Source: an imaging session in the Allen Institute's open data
# Inhibitory neurons in visual cortex build a late response while a grating repeats and lose most of it just after a change

A repeated stimulus usually draws weaker and weaker responses from sensory cortex. Many of the inhibitory neurons recorded here, in the upper layers of primary visual cortex (V1) of one mouse early in training, did the opposite. Their main response to a flashed grating grew over ten or more repetitions. When the grating changed orientation they answered the first new flash in full, lost about two thirds of that response on the second, and began to build it again. All this happened while the mouse neither licked nor moved its wheel.

The population held two other surprises. Its largest visual peak was timed by the disappearance of the grating. And although almost any movement excited it, drinking a reward interrupted that excitation.

## The circuit and the experiment

Layer 2/3 of V1 combines visual input, relayed from the thalamus largely through layer 4, with signals about movement and arousal. Other work has established a division of labour among its inhibitory neurons. Parvalbumin (PV) cells pool local excitation and return fast inhibition near the cell bodies of pyramidal neurons. Somatostatin (SST) cells inhibit dendrites and favour large, strong stimuli. Cells containing vasoactive intestinal peptide (VIP) follow arousal and inhibit SST cells, which inhibit them in return.

This six-month-old male mouse expressed the calcium indicator jGCaMP8s in inhibitory neurons of all classes. The recording cannot tell the classes apart, so every assignment to a class below is a guess. It covers 277 cell bodies in three of eight imaged planes, 121, 161 and 194 micrometres deep, each 400 micrometres across and imaged 9.5 times a second for an hour. Activity is given as the percentage change in fluorescence from baseline (ΔF/F). No pupil or eye measurements were available.

A stationary grating appeared for a quarter of a second every three quarters of a second, with grey in between. It turned by a right angle 302 times in 4,805 flashes, and a prompt lick after such a change earned water. The mouse was a weak performer. In the first 38 minutes it licked after 30% of changes, against 8% of comparable repeats. After that it answered only one of 117. It earned 44 rewards and was given 23 smaller ones free. It was also sedentary, running for less than 4% of the hour, which left long stretches in which vision could be studied apart from movement.

## The late response collapses one flash after a change

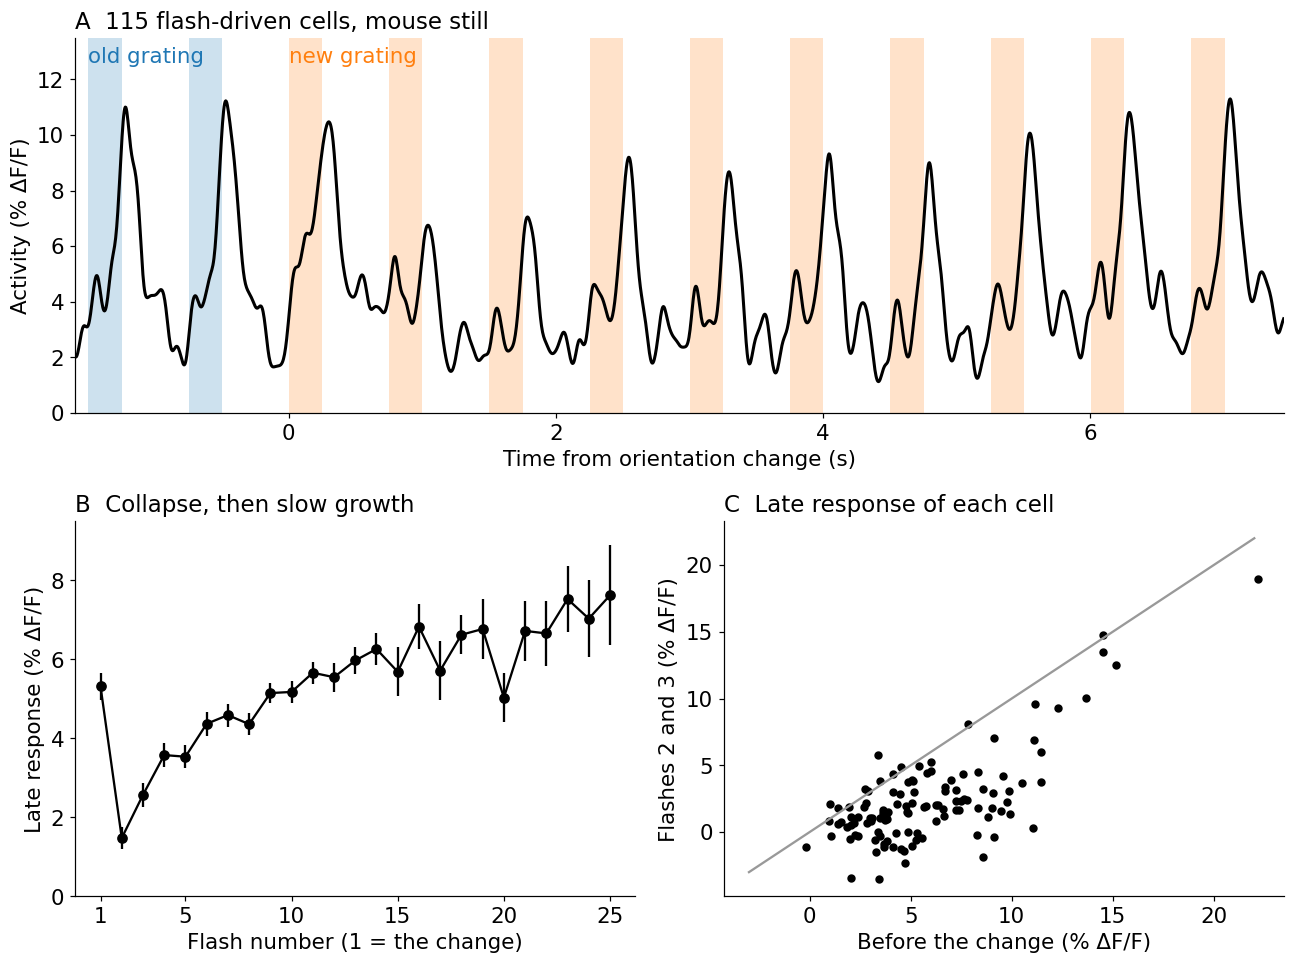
*A: mean activity around 98 changes during which the mouse neither moved the wheel nor licked. Shading marks flashes. B: the late response over all still flashes, with standard errors. C: cells below the line lost response after the change.*

The main visual response came late, 200 to 330 milliseconds after flash onset. In 115 cells (42%), called flash-driven here, this late response reliably exceeded the surrounding grey periods by at least 2%. They made up a third of the shallowest plane and about half of the deepest.

Around 98 changes that played no part in choosing these cells, the late response averaged 5.8% before the change and 5.7% on the first flash of the new grating. On the second flash it was 2.1%, a fall of 65% (95% confidence interval 53 to 76%). By the ninth and tenth flashes it had climbed back to 5.2%, and in long runs it approached 6.7%. The time constant of this growth was about 4.6 seconds (interval 3.3 to 6.4). Of the 115 cells, 105 responded less on the second and third flashes than before the change. In the whole population, 84 cells fell significantly and none rose.

The early response behaved differently. The brief peak at flash onset showed no comparable growth, and between 60 and 180 milliseconds activity on the change flash was twice that on the preceding repeats, 3.7% against 1.8%. Nineteen cells showed this increase individually and one showed a decrease.

The collapse appeared in all three planes, for all four gratings used, and in both halves of the session. Equally still periods without a change showed none. It was as deep in cells with no orientation preference, so it does not reflect a handover between differently tuned cells. The surrounding mesh of inhibitory axons and dendrites, the neuropil, showed it too, but the cell bodies still lost 57% after the entire neuropil signal was subtracted. The ten most strongly driven cells lost as much as the rest, about 4 percentage points, but this was only 29% of their response and they had recovered by the fourth flash.

Growth of this kind has precedents. During a sustained high-contrast stimulus, PV and VIP cells in V1 become more responsive with time constants of 6 to 8 seconds, while most SST cells weaken (Heintz and colleagues, Nature Communications, 2022). Over days, layer 4 SST cells come to favour a familiar grating and PV cells a novel one (Hayden and colleagues, Journal of Neuroscience, 2021).

One plausible account has two parts. A slowly building, stimulus-specific input recruits the interneurons, and a change resets it. A separate burst of unadapted excitation hides the reset for exactly one flash. Alternatively, the change could trigger a general suppression that wears off over seconds, or a pupil response that went unmeasured. If the calcium signal tracks inhibitory output, pyramidal neurons receive least of this late inhibition about one to two seconds after a change.

## The largest peak follows the end of the flash

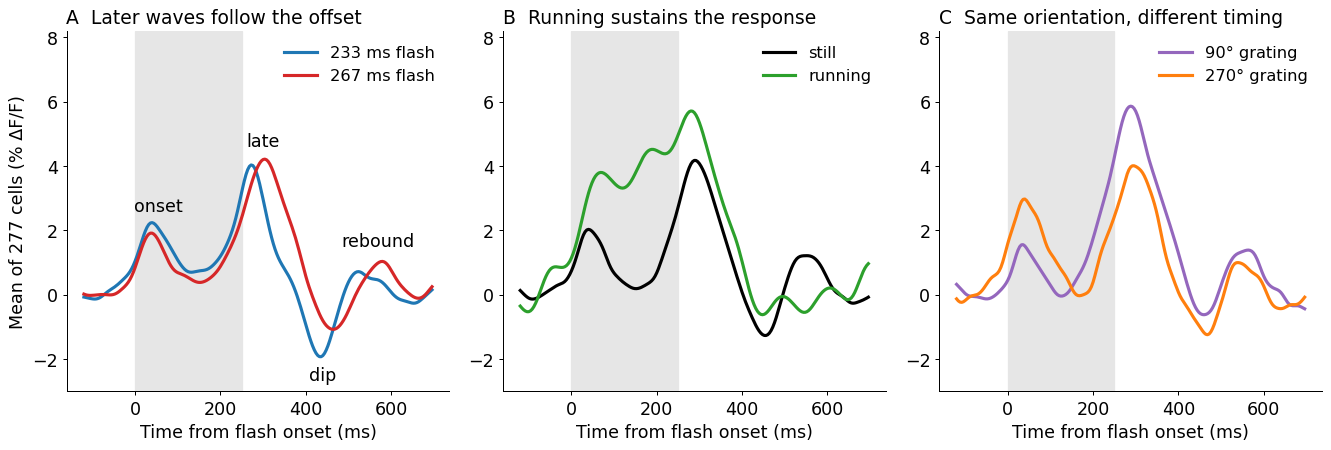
*Mean response of all cells to one flash. Shading marks the usual 250 millisecond flash.*

In the still mouse, each flash produced three waves. An onset peak of about 2% came near 40 milliseconds and had almost vanished by 150, with the grating still on the screen. The late peak, twice as high and carried mainly by the flash-driven cells, came near 290 milliseconds. Activity then dipped below its starting level near 450 milliseconds and rebounded near 540. The first rise comes implausibly soon, so these times are probably all early by a few tens of milliseconds; the intervals between them are unaffected.

Three peaks a quarter of a second apart look like a 4 hertz oscillation started by the flash. An accident of the display tests that idea: 588 flashes lasted 233 milliseconds and 532 lasted 267. An oscillation started by the onset should ignore this difference of about 33 milliseconds. Instead, the longer flashes delayed the late peak by 32 milliseconds (interval 24 to 40) and the dip by 32 (20 to 44). The onset peak barely moved. The rebound was also delayed, in the neuropil by 40 milliseconds (28 to 56).

The late wave starts to rise before the grating ends, so it probably combines a delayed response to the grating with a response to its removal. The dip and rebound belong to the removal. A likely mechanism is that the offset delivers a synchronous volley of excitation, which is followed by a pause and a rebound in the loop between thalamus and cortex. Familiar stimuli can evoke oscillations near 5 hertz in mouse V1 (Gao and colleagues, Journal of Neuroscience, 2021), and the rebound may be one damped cycle of a related process.

## Running changes the shape of the response

During the 208 flashes seen while running, the cells stayed active for as long as the grating was present (panel B above). Activity between 100 and 200 milliseconds stood 3.9% above its level before the flash, compared with 0.4% in stillness. The late peak grew much less, from 4.2% to 5.7%, and 86% of flash-driven cells had a larger late response. The rebound, a rise of 2.5% out of the dip in stillness, shrank to an insignificant 0.2%. It was reduced, but not abolished, in the neuropil.

Running therefore did more than multiply the response. In stillness the interneurons mainly marked the beginning and end of the flash, and during running they also reported its presence. This fits the known shift of thalamus and cortex from burst-and-pause activity towards sustained firing with arousal. The evidence comes from only about a dozen bouts, and running cannot be separated from the arousal that accompanies it.

## Gratings of the same orientation are not equivalent

The four gratings formed two pairs, 0° with 180° and 90° with 270°. Within a pair the bars share an orientation and presumably differ in where the light and dark stripes fall. Orientation preference in the late response was common but weak. It was significant in 86 cells, and the typical flash-driven cell responded only about a third more to its better orientation.

Yet the 90° and 270° gratings drove the population quite differently (panel C above). The 270° grating gave the larger onset peak, 3.0% against 1.6%, and the 90° grating gave the larger late peak, 5.9% against 4.0%. Among cells with a significant difference, about nine in ten favoured 270° at onset, and as large a share favoured 90° in the late wave. The other pair gave nearly identical average responses.

This exchange is what one would expect if the imaged patch looked mostly at one stripe and preferred one direction of brightness change. A stripe that darkens the patch on appearing brightens it on leaving, and the opposite stripe does the reverse. In support, the difference in the neuropil varied smoothly from one side of the field to the other (correlation with position 0.71), as a map of visual space would predict. Mouse V1 also contains domains dominated by responses to light or to dark (Tring and colleagues, Nature Communications, 2022). Receptive fields were not mapped here, so this explanation remains a guess.

From the fourth flash of a run onwards, the population pattern gave the orientation of 98% of held-out flashes, both before and after the mouse stopped working. It separated 90° from 270° on 99%, and 0° from 180° on 92%. This accuracy rested on fluorescence accumulated over several flashes: the grey intervals alone gave the orientation 96% of the time, and the increment from a single flash only 77%. After a change, the pattern took 0.9 seconds to resemble the new orientation more than the old. Lingering calcium could explain this persistence, so it is not evidence of memory.

## Small movements recruit nearly the whole population

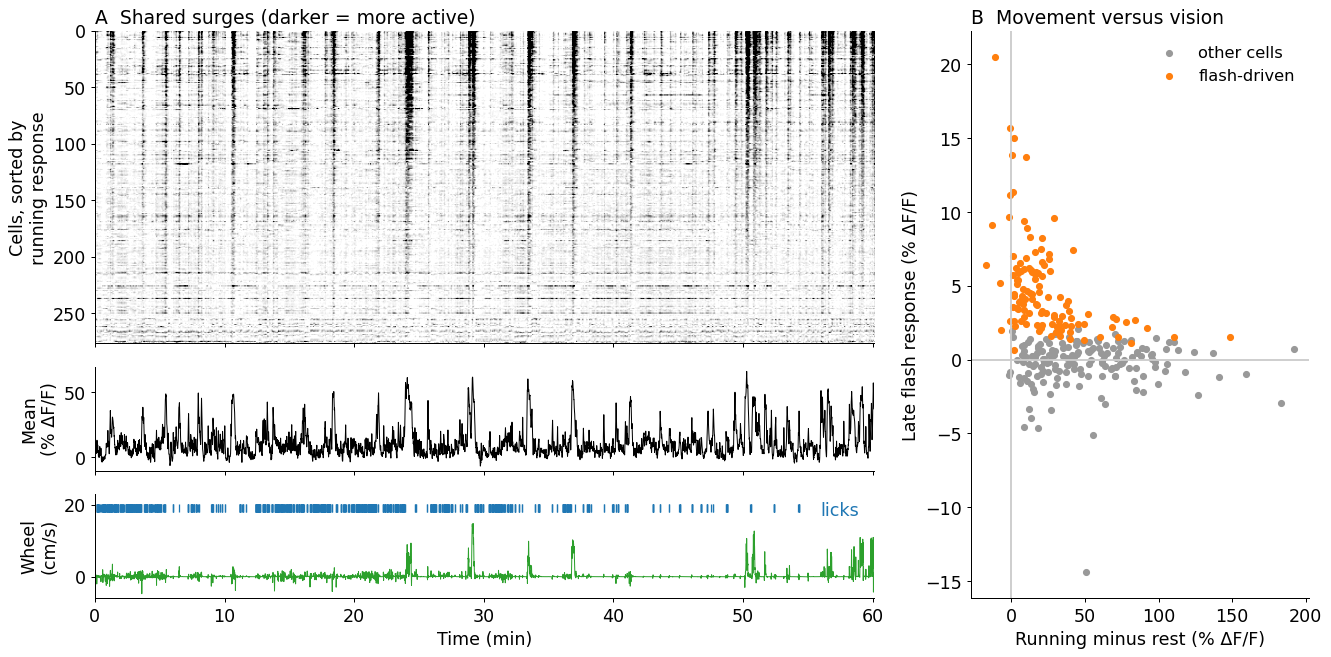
*A: all cells over the hour, with their mean activity, the wheel and the licks. B: each cell's response to running against its late response to flashes in stillness.*

The flash responses rode on much larger events. On 49 occasions, mean activity rose more than 15 percentage points above its usual level for at least two seconds. These surges lasted a median of 7 seconds, filled 13% of the hour and typically involved three quarters of the cells. One shared pattern accounted for 38% of the variance in activity. The median correlation between two cells was 0.33 over the session and 0.13 at rest, and it fell only slightly with distance.

Every surge came with some wheel movement, but only 17 came with sustained running faster than 2 centimetres a second. In the other 32 the mouse rocked or nudged the wheel, often licking too. These surges were shorter, about 5 seconds against 13, and peaked at 38% against 53%. They nevertheless recruited the same cells in nearly the same proportions as running did (correlation across cells 0.93). Only about one small movement in ten came with a surge, however. The others raised activity by about 7 points, still across more than 90% of cells.

Running itself raised activity in 247 cells (89%), and the median change across all cells was 29%. Only five cells fell. Displacement of the brain should brighten some cells and dim others, so it explains this one-sided result poorly. Nor does neuropil explain it, since 98% of the excited cells brightened more than their surroundings.

The likely cause is a widely broadcast arousal signal, such as acetylcholine, that needs little locomotion to engage it. The result agrees with the finding that running excites VIP, SST and PV cells alike during visual stimulation (Pakan and colleagues, eLife, 2016).

## The cells most moved by running mostly lack the late response

The size of the running response was a stable property of each cell, correlating at 0.95 between earlier and later bouts. It was inversely related to the late visual response (rank correlation −0.43), among both bright and dim cells, but unrelated to the onset response.

At one extreme, 84 cells rose by more than 50% during running. Only about one in ten was flash-driven, compared with 53% of the rest. They still registered the grating: 37 rose at its onset and 61 dipped after it ended. Their activity was also the most episodic, concentrated in rare large events. At the other extreme, the ten most strongly flash-driven cells changed their mean level by a median of only 1% during running. Most cells lay between the extremes.

The population also divided after a run. Three to seven seconds after the mouse stopped, 129 cells were still above their resting level, while 37, mostly weak responders to running, had sunk about 12% below it.

VIP and SST cells inhibit each other and prefer weak and strong visual contrast respectively (Millman and colleagues, eLife, 2020). It is tempting to see VIP cells in the movement-dominated group, SST cells in the small, strongly visual group, and many PV cells in the middle. Only molecular identification could confirm this.

## Drinking interrupts the movement response

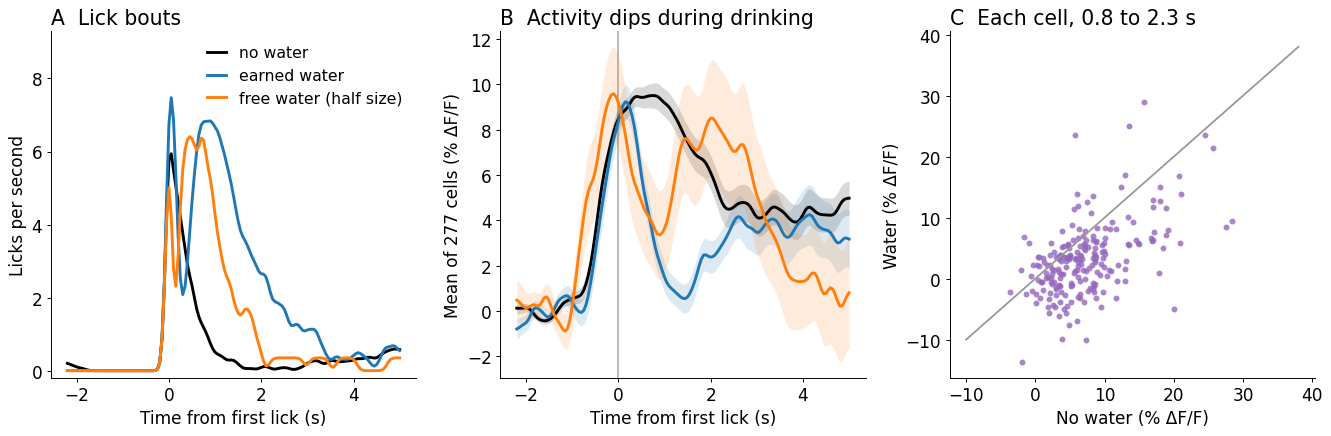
*Lick bouts with and without water. Bands show standard errors. C: change from the level before the bout in the 213 cells away from the image edge.*

Even a fruitless lick bout excited 263 of the 277 cells. Their activity was halfway to its peak 0.4 seconds before the tongue touched the spout, so the signal belongs to the start of an action, well before its outcome.

Bouts with and without water began alike and then diverged. Between 0.8 and 2.3 seconds after the first lick, activity remained 7.1% above baseline in 198 dry bouts but only 3.0% above it in 63 rewarded bouts. This happened although the mouse licked more for water, a median of ten times against three. Rewards always followed a grating change, but the change alone accounted for only about 1.2 points of the difference. With that allowed for, 81 cells were significantly less active with water and 14 were more active. The gap survived allowance for wheel movement and time in the session, and long dry bouts showed no such drop.

The dip lasted about as long as the drinking. Earned rewards took two seconds to drink and held activity to 1.7% in this window. The half-sized free ones took about one second and caused a similar but briefer dip, leaving 6.0%.

Licking evidently also shifted the brain, because the largest differences, of both signs, belonged to cells at the very edge of the image. Individual cells are therefore suspect, but the average gap was unchanged away from the edge and also appeared in the neuropil.

Reward activates most VIP cells across the cortex in mice learning an auditory task (Szadai and colleagues, eLife, 2022). Here even the movement-dominated cells, the likeliest VIP candidates, rose only about half as much with water as without it. Settling down to drink may suspend the arousal signal that accompanies an attempt, or a failed attempt may prolong it.

## What the session suggests

In this one mouse, the same inhibitory network carried signals on three timescales. Within a fraction of a second it marked the appearance and especially the disappearance of a grating. Over several seconds it registered how long that grating had been repeating, even while the animal ignored the task. Over seconds to tens of seconds it followed movement, with swings several times larger than its visual responses. Excitatory neurons were not recorded, so the effect on them is an inference. One session also cannot say whether the growth with repetition is a product of training or was there from the start.

